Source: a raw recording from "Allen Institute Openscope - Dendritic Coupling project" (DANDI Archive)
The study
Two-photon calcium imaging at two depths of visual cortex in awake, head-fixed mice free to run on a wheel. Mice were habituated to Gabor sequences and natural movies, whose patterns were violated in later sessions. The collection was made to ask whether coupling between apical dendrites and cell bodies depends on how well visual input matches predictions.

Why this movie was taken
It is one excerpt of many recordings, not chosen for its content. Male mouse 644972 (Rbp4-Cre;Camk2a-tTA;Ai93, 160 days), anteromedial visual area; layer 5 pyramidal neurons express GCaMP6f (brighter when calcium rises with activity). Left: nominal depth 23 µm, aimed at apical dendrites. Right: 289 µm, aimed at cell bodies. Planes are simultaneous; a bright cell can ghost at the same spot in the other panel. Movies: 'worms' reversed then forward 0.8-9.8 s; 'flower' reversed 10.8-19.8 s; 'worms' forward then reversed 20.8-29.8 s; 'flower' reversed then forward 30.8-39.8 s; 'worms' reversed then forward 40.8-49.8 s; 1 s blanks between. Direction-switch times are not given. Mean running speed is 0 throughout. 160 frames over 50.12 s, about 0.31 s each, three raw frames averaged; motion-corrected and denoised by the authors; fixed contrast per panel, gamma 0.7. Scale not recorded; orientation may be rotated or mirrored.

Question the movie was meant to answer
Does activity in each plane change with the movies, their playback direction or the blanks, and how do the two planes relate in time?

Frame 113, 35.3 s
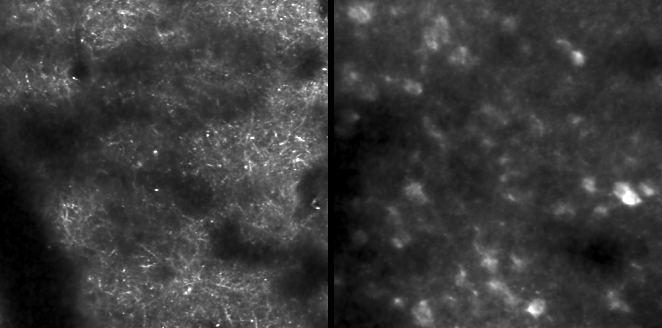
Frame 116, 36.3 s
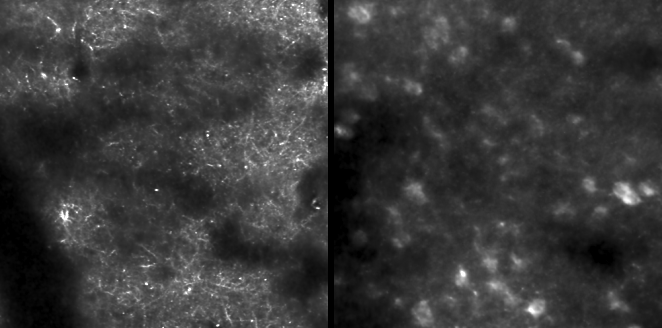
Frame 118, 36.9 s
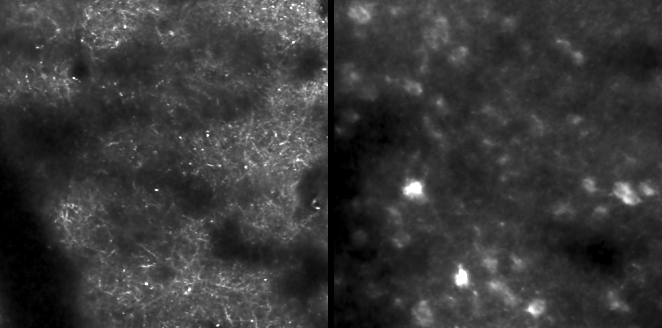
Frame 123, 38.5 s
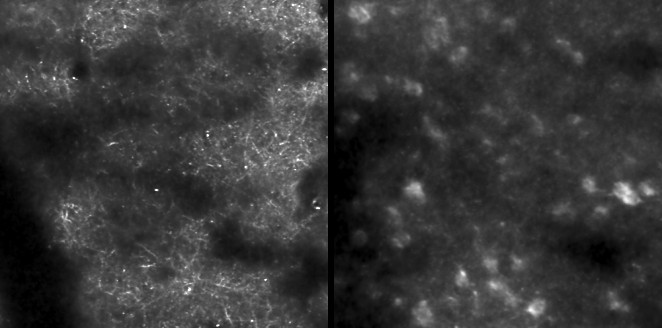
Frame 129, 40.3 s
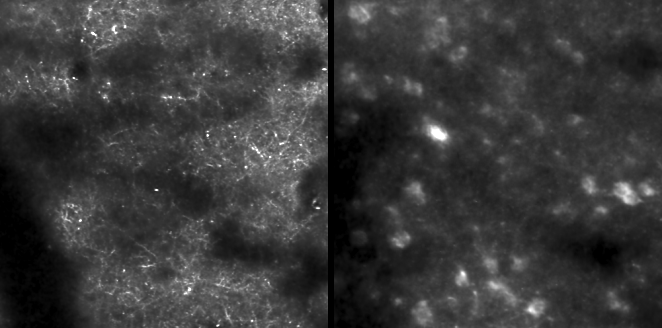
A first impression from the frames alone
Candidate radially aligned tuft-soma pair in which the tuft brightens first, twice. The branch cluster flares at 35.9-36.3 s and fades as the dispersed soma rises, saturating at 36.9 s. It flares again at 37.5 s, and the soma rebounds at 37.8 s. The cluster is offset from the soma's matching position by less than about a tenth of the field width. This argues against a plain ghost but fits a layer 5 apical dendrite rising roughly radially. If they are one cell, this local lead differs from the zero-lag population relation and would suit tuft input or a dendritic spike preceding somatic bursting. The link is untraced, and two repeats could be chance, shared input, or a different cell.

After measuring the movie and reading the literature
Dendrite flares just before a nearby cell body
In one awake mouse, a small cluster of surface dendrites in visual cortex lit up twice, each time a fraction of a second before a cell body almost beneath it, but the two were not traced to one neuron and are more likely different neurons active in the same busy few seconds.

Whether this tuft and this soma are one neuron was not tested and cannot be from this clip. What is seen is an order of events, twice, in one movie.

Layer 5 neurons raise an apical tuft to the cortical surface, where much top-down input arrives. A V-shaped group of tuft branches jumps at frame 115, fades by 117 and jumps again at 120. A soma offset by about 30 px in the deep plane jumps at 117 and 121. The same branches flare both times. Motion is negligible, saturation touches only the soma's peaks, and position and delay rule out a plain ghost. In the second event both peak at frame 121, and three-frame averaging means that lead may be close to nothing. The first lead, two whole frames, cannot come from averaging alone. The authors' denoising could have altered timing, and the 50 s excerpt allows only two events.

The stronger reading, one neuron with its tuft leading, gains little support. Over six movies, 1 of 418 near pairs has the soma following every tuft onset by one or two frames, and that one is this pair; 12 of 11,641 far pairs do so, so nearness does not favour the order. Zero-lag matches, by contrast, are enriched among near pairs, 7 of 418 against 54 of 11,641. Jittering onsets by up to three frames reproduces a match for this tuft in 9.2% of runs, for a pair picked by eye. And when the soma is brightest the tuft sits at 15% of its own maximum, although in traced V1 cells large events couple strongly (PMC6974354).

Several results speak for the single neuron. No other of the 45 deep ROIs follows both flares. The pair survives the strictest threshold, when every far match has gone. Wider jitter gives 4.6% and 2.1%. Near onset pairs in this movie lean slightly toward a tuft lead. Against that, at the loosest thresholds the tuft has a third onset that the soma ignores, and the soma has a weak event at frame 150 without the tuft. The next day's recording of the same field is silent on the matter.

Weighing these, two neighbouring neurons active in one busy stretch is about 80% likely, and a tuft-led single neuron about 12%. The nearest paper opened already shows coincident peaks up to about 1 s apart in traced cells, so only the repeated order in an untraced pair is left as new. A trace to another soma, or no lead over all 37,456 raw frames, would end it; a steady lead over many events would revive it.

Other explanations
One neuron, tuft leading soma, about 12%. For: offset compatible with a roughly radial apical dendrite; same branches and soma twice; unique match. Against: lead not constant; soma flat (0.22-0.28) through two frames of near-maximal tuft signal; tuft near baseline during the largest soma event; soma event at 150 without tuft. Abstract-only counterpoint: PMC7334021 reports less dendritic excitability in layer 5 neurons of secondary visual cortex, which could make an empty tuft less odd.
One neuron with no true lead, delay from indicator kinetics, averaging or denoising, about 5%. For: event 2 could have almost no raw lead; the authors' denoising may reshape timing and cannot be tested here. Against: event 1 has two whole frames of separation.
True partner elsewhere: (5,130) fits flare 1 only and (41,292) flare 2 only; a soma outside the planes or field is part of the best explanation.
Ghost, about 1%: ghosts share position and lag, this does neither.
Motion or focus, below 1%: shifts at most 0.15 px.

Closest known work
PMC6974354 (opened, passages), the nearest: semi-simultaneous calcium imaging of traced V1 layer 5 soma, trunk and tuft. Same: paired compartments in awake mice; a supplement plots intervals between coincident peaks, largest about 1 s, so a delay of this size is already on record in traced compartment pairs. Different: traced cells, V1, planes 170 um apart; almost all distal events had proximal partners and most losses were soma-to-tuft; no repeated tuft-first sequence in passages read. Left as new: only the order, twice, in an untraced AM pair.
PMC13277889 (opened, passages): synaptic input around tuft spikes in premotor layer 5; no soma-tuft lead in passages read.
PMC13537764 (opened, passages): tuft and somatic encoding in frontal cortex; authors suspect most tuft activity coincides with somatic spiking.
PMC10860604 (opened, passages): same programme, compartments recorded separately.
PMC7334021 (not opened, abstract): layer 5 dendritic excitability lower in secondary than primary visual cortex.
PMC10192216 (not opened, abstract): the earlier dataset.

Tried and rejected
Mean lagged correlation of tuft and deep ROIs in six movies peaks at lag 0 in every distance bin; no tuft lead for near pairs. Pairs under 8 px not used: ghosts cannot be separated from vertical cells.
Circular-shift null: too lenient because it removes surges; replaced by onset jitter, which still treats soma A's two onsets as given.
An earlier all-pairs jitter gave at least one near match in 8.3%, 4.5% and 3.7% of runs; the target-specific version agrees. Far matches in this movie (3) exceed their jitter mean of 0.78, so jitter may understate how often order arises, or one double-counted dendrite inflates it.
Next-day raw tuft-soma r of 0.54 at lag 0 drops to 0.18 after annulus subtraction and the tuft follows the annulus at 0.58: background.
A local surge is clear in the tuft plane (35 onsets in frames 111-120, 37 in 21-30) but weaker in the deep plane (8, equal to frames 21-30; other bins 0-7).
Whole-session lead time, z-stack tracing and undenoised traces could not be run.

